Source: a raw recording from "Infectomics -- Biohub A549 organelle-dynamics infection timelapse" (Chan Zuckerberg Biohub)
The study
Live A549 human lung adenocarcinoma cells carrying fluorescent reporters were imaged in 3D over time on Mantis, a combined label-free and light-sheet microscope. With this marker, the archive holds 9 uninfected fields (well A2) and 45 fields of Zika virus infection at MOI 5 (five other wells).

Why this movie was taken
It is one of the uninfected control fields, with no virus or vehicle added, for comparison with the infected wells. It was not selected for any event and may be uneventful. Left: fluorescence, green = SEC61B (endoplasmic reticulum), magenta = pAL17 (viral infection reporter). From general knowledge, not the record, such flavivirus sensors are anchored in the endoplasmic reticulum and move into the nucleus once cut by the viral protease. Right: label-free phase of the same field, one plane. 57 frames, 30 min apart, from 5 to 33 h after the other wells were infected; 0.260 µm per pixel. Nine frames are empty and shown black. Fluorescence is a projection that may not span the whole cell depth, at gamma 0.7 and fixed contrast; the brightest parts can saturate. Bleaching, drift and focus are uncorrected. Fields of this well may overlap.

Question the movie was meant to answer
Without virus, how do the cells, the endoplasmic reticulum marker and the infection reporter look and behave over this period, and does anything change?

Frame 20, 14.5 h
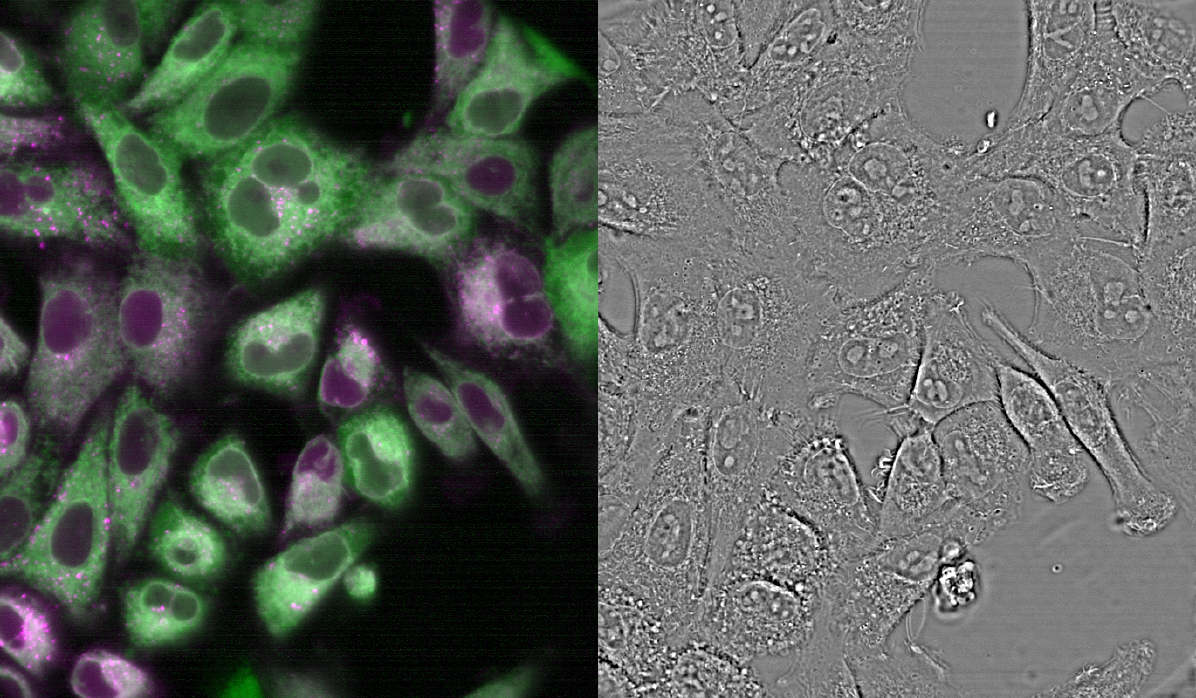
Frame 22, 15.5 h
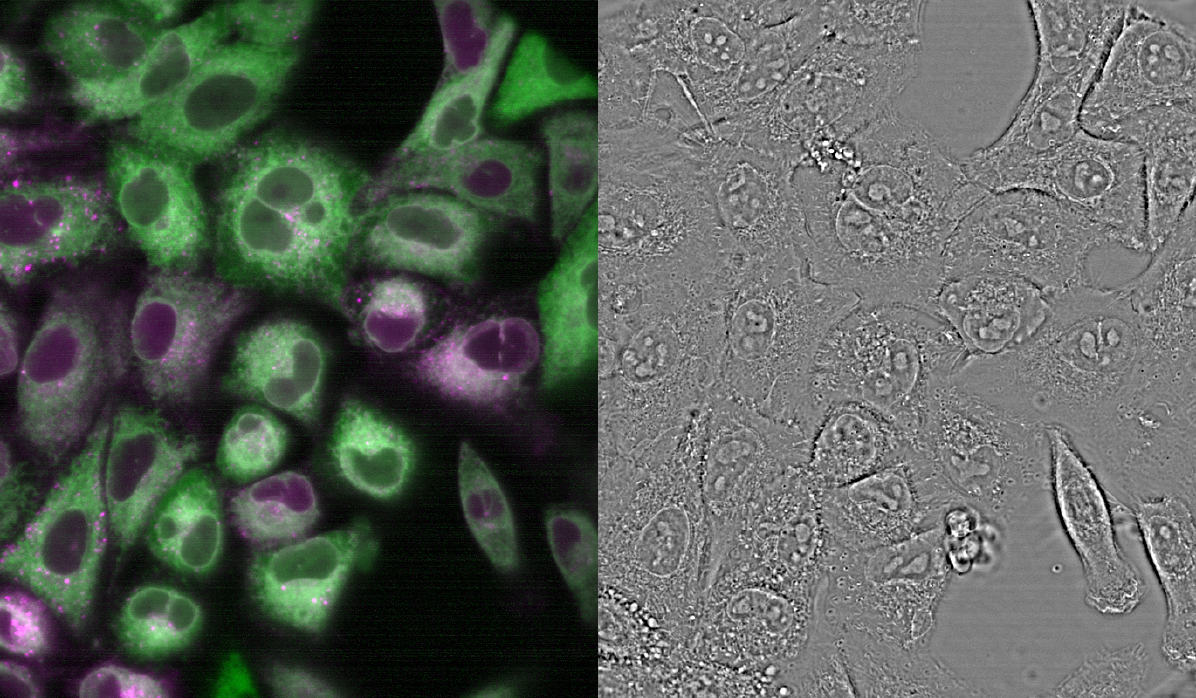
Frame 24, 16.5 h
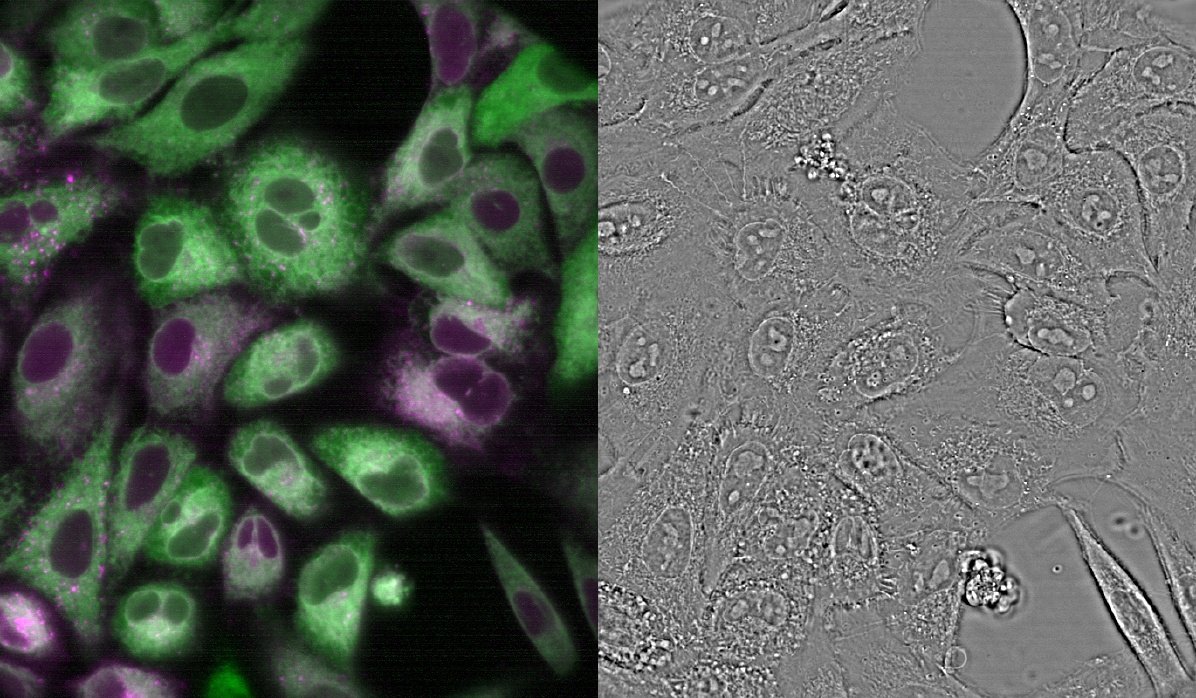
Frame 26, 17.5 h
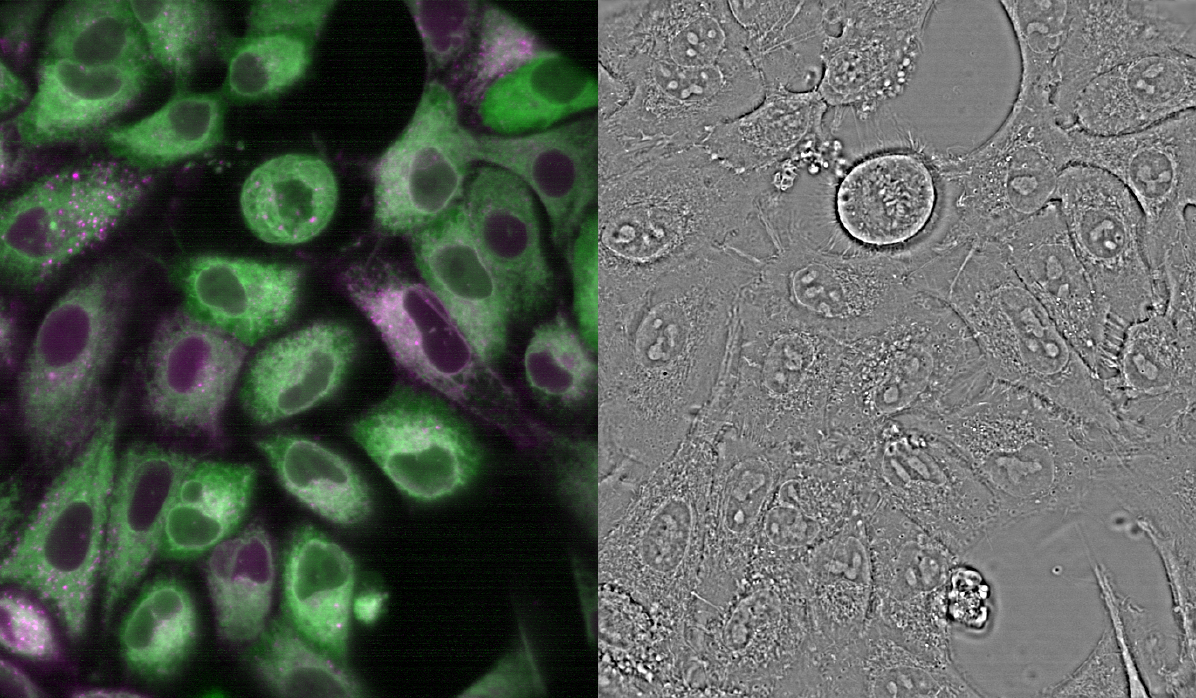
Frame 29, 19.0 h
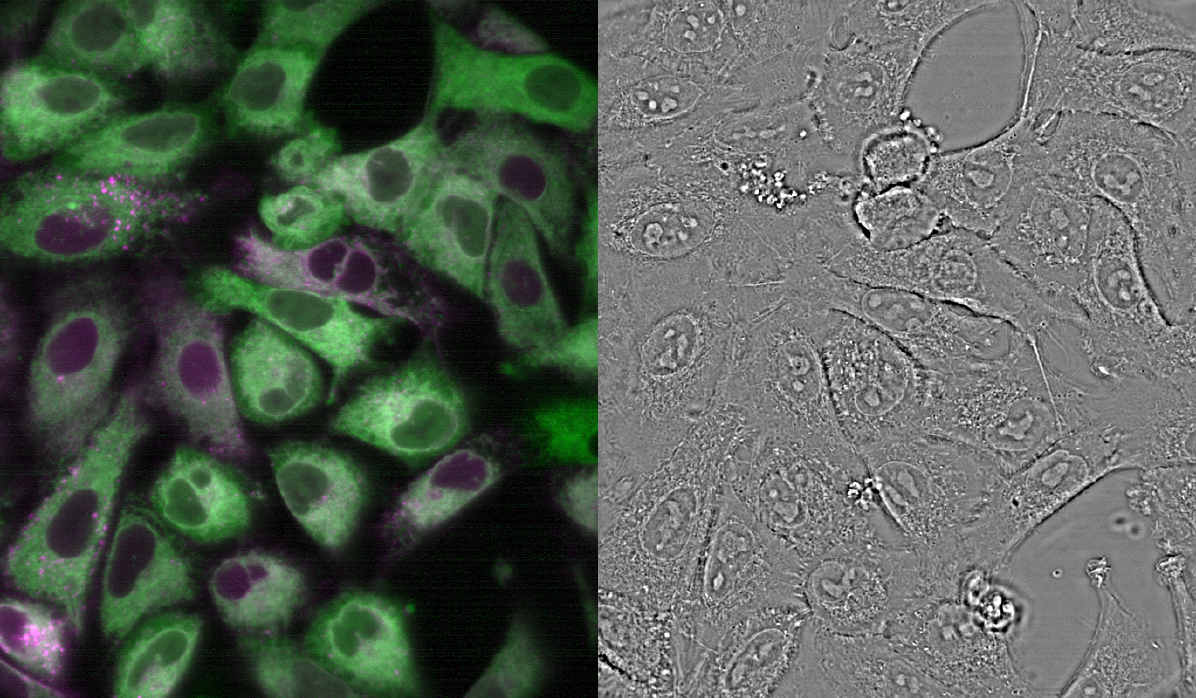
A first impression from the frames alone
SEC61B rises inside still-rimmed nuclear compartments as SEC61B strands converge between them, just before rounding. At 16.5 h the compartments are dark inside. At 17.0 h their rims are still drawn, but the interiors carry clearly more SEC61B signal, and thin SEC61B-positive strands meet at one point between them. By 17.5 h the cell is a sphere with one central ER gap. Established knowledge: microtubules and dynein pull on the envelope near centrosomes in prophase. Inference: this may be a rare snapshot of envelope tearing or partial leakage before full breakdown, shared by several compartments. Cell thickening, which puts more out-of-focus ER over the nuclei, is the main alternative.

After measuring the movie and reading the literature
Three nuclear compartments leak before visibly tearing
In one uninfected cell about to divide, all three nuclear compartments lost a third to a half of their red reporter signal while their outlines still looked closed, which fits the known leaky first step of nuclear envelope breakdown; the green rise first reported was mostly a colour-overlay effect.

What could not be tested comes first. There are no z-planes and no tubulin, centrosome, lamin or pore marker, so whether the envelope is truly closed, and what makes the strands, is unknown. A check for the lost reporter in the cytoplasm found no clear gain.

A cell with three nuclear compartments enters mitosis in an uninfected field. The first reader saw ER marker rising inside them at 17.0 h. In this cell it does not: green is 237 before and 222-244 after. The magenta reporter falls, 130 to about 68 in the two large compartments and about 133-151 to 88 in the small one. Removing magenta makes a grey nucleus look green. Thirteen neighbours hardly change. Thickening of the cell cannot halve one colour and spare the other.

The nucleoli and nuclear outline vanish from phase in the same frame, and the cell is a sphere in the next. Strands run from one junction into two of the three compartments. A centrosome there is plausible but unmarked, and projection could lay strands over a nucleus.

A neighbouring field images the same cell and shows ragged, indented compartments at the same frame number. Drift of other nuclei puts that view about 2 min later. A second cell in the overlap supports this order: the main view shows a smooth nucleus with little change, 68 to 61, while the other shows 84 to 52 and an indented outline. There green also rose, 161 to 201, so flat green is not universal.

In four control fields of one well, 7 bright nuclei of 1,932 links lost magenta in this way, against 2 in the mirror test. Five were followed by rounding or division, one could not be followed and one was not mitotic. Three of the five still had an outlined nucleus. Mitoses were not counted, so no rate is given. A second cell with two compartments showed no clear leak. One infected field gave no case but was not a fair test.

The likely cause is escape of soluble reporter as nuclear pores come apart. Related reporters carry an import signal; the make-up of pAL17 is not given. Leakage of an import reporter past a continuous lamina is published in chicken cells, and permeabilisation followed by microtubule-driven rupture is the accepted sequence in mammalian cells. What remains is one well-caught example in a three-compartment cell, and a caution that this reporter's nuclear signal can dip in mitosis without virus.

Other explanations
(1) SEC61B leaks into the nucleus. For: greener overlay; green +25% in fov8 53. Against: flat in the main cell and fov1 48 (133 to 142); SEC61B is a membrane protein. 0.03. (2) Cell thickening adds out-of-focus ER. For: rounding follows; may explain the green rise in fov8 53. Against: cannot halve magenta. 0.03 as main cause. (3) Less out-of-focus or neighbouring magenta as the bright perinuclear patch scatters. For: the patch scatters over frames 22-25, magenta 4-10 px from the nuclei falls slowly (278 to 248), and no cytoplasmic gain is seen. Against: interior magenta stays 130-139 through frames 21-24 while the patch is already scattering, then halves in one step; the drop recurs in cells without such a patch (fov1 48). 0.08. (4) Focus, gain or bleaching. Against: 13 bystanders. Below 0.01. (5) Strands lie over or under the nuclei, or are ordinary interphase folds. For: projection; a faint line precedes the leak; fov0 frame 30 shows long intranuclear lines. 0.35 for the strands alone.

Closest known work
Nearest: PMC8823707 (opened in passages): in chicken DT40 cells 3xGFP-NLS leaks to the cytoplasm while lamin B1 still looks continuous. Same: soluble nuclear marker lost before visible envelope loss. Differs: species, synchronised cells, lamin rather than ER marker, passages read do not treat several compartments in one cell. PMC7028370 (opened in passages): starfish oocytes; states that breakdown starts with partial permeabilisation by pore disassembly, then rupture, by microtubules and dynein in mammalian cells (citing Beaudouin 2002 and Salina 2002, not opened). PMC9640912 and PMC12336820 (opened in passages): ER-anchored NLS-tagged protease reporters; mitotic loss not discussed in the passages read. Abstract only: PMC5974750 (dynein-driven tearing), PMC10338514 (prophase nuclear shape fluctuations), PMC6721583 (asynchronous micronucleated cells). Left as new: only the example in one cell with three compartments, and the note on this reporter.

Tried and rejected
A static low nuclear/ring threshold also picked a persistent low-magenta interphase cell and edge nuclei. Hand boxes were misled by the nucleolus and a strand; replaced by segmented medians. Overlap of main with fov1 or fov0 not established (r 0.34-0.54). Mass balance gave no clear cytoplasmic gain. Infected field: no usable case. Could the processing produce it? Projection can make holed rims look closed and place strands over a nucleus; a slice range that misses part of the cell could change the amount of out-of-focus light. Gamma was inverted; the nuclear values (raw grey about 37-103) are far from saturation; the 30 min excerpting hides true order within a frame. None of these would halve one channel and leave the other flat in one cell only.

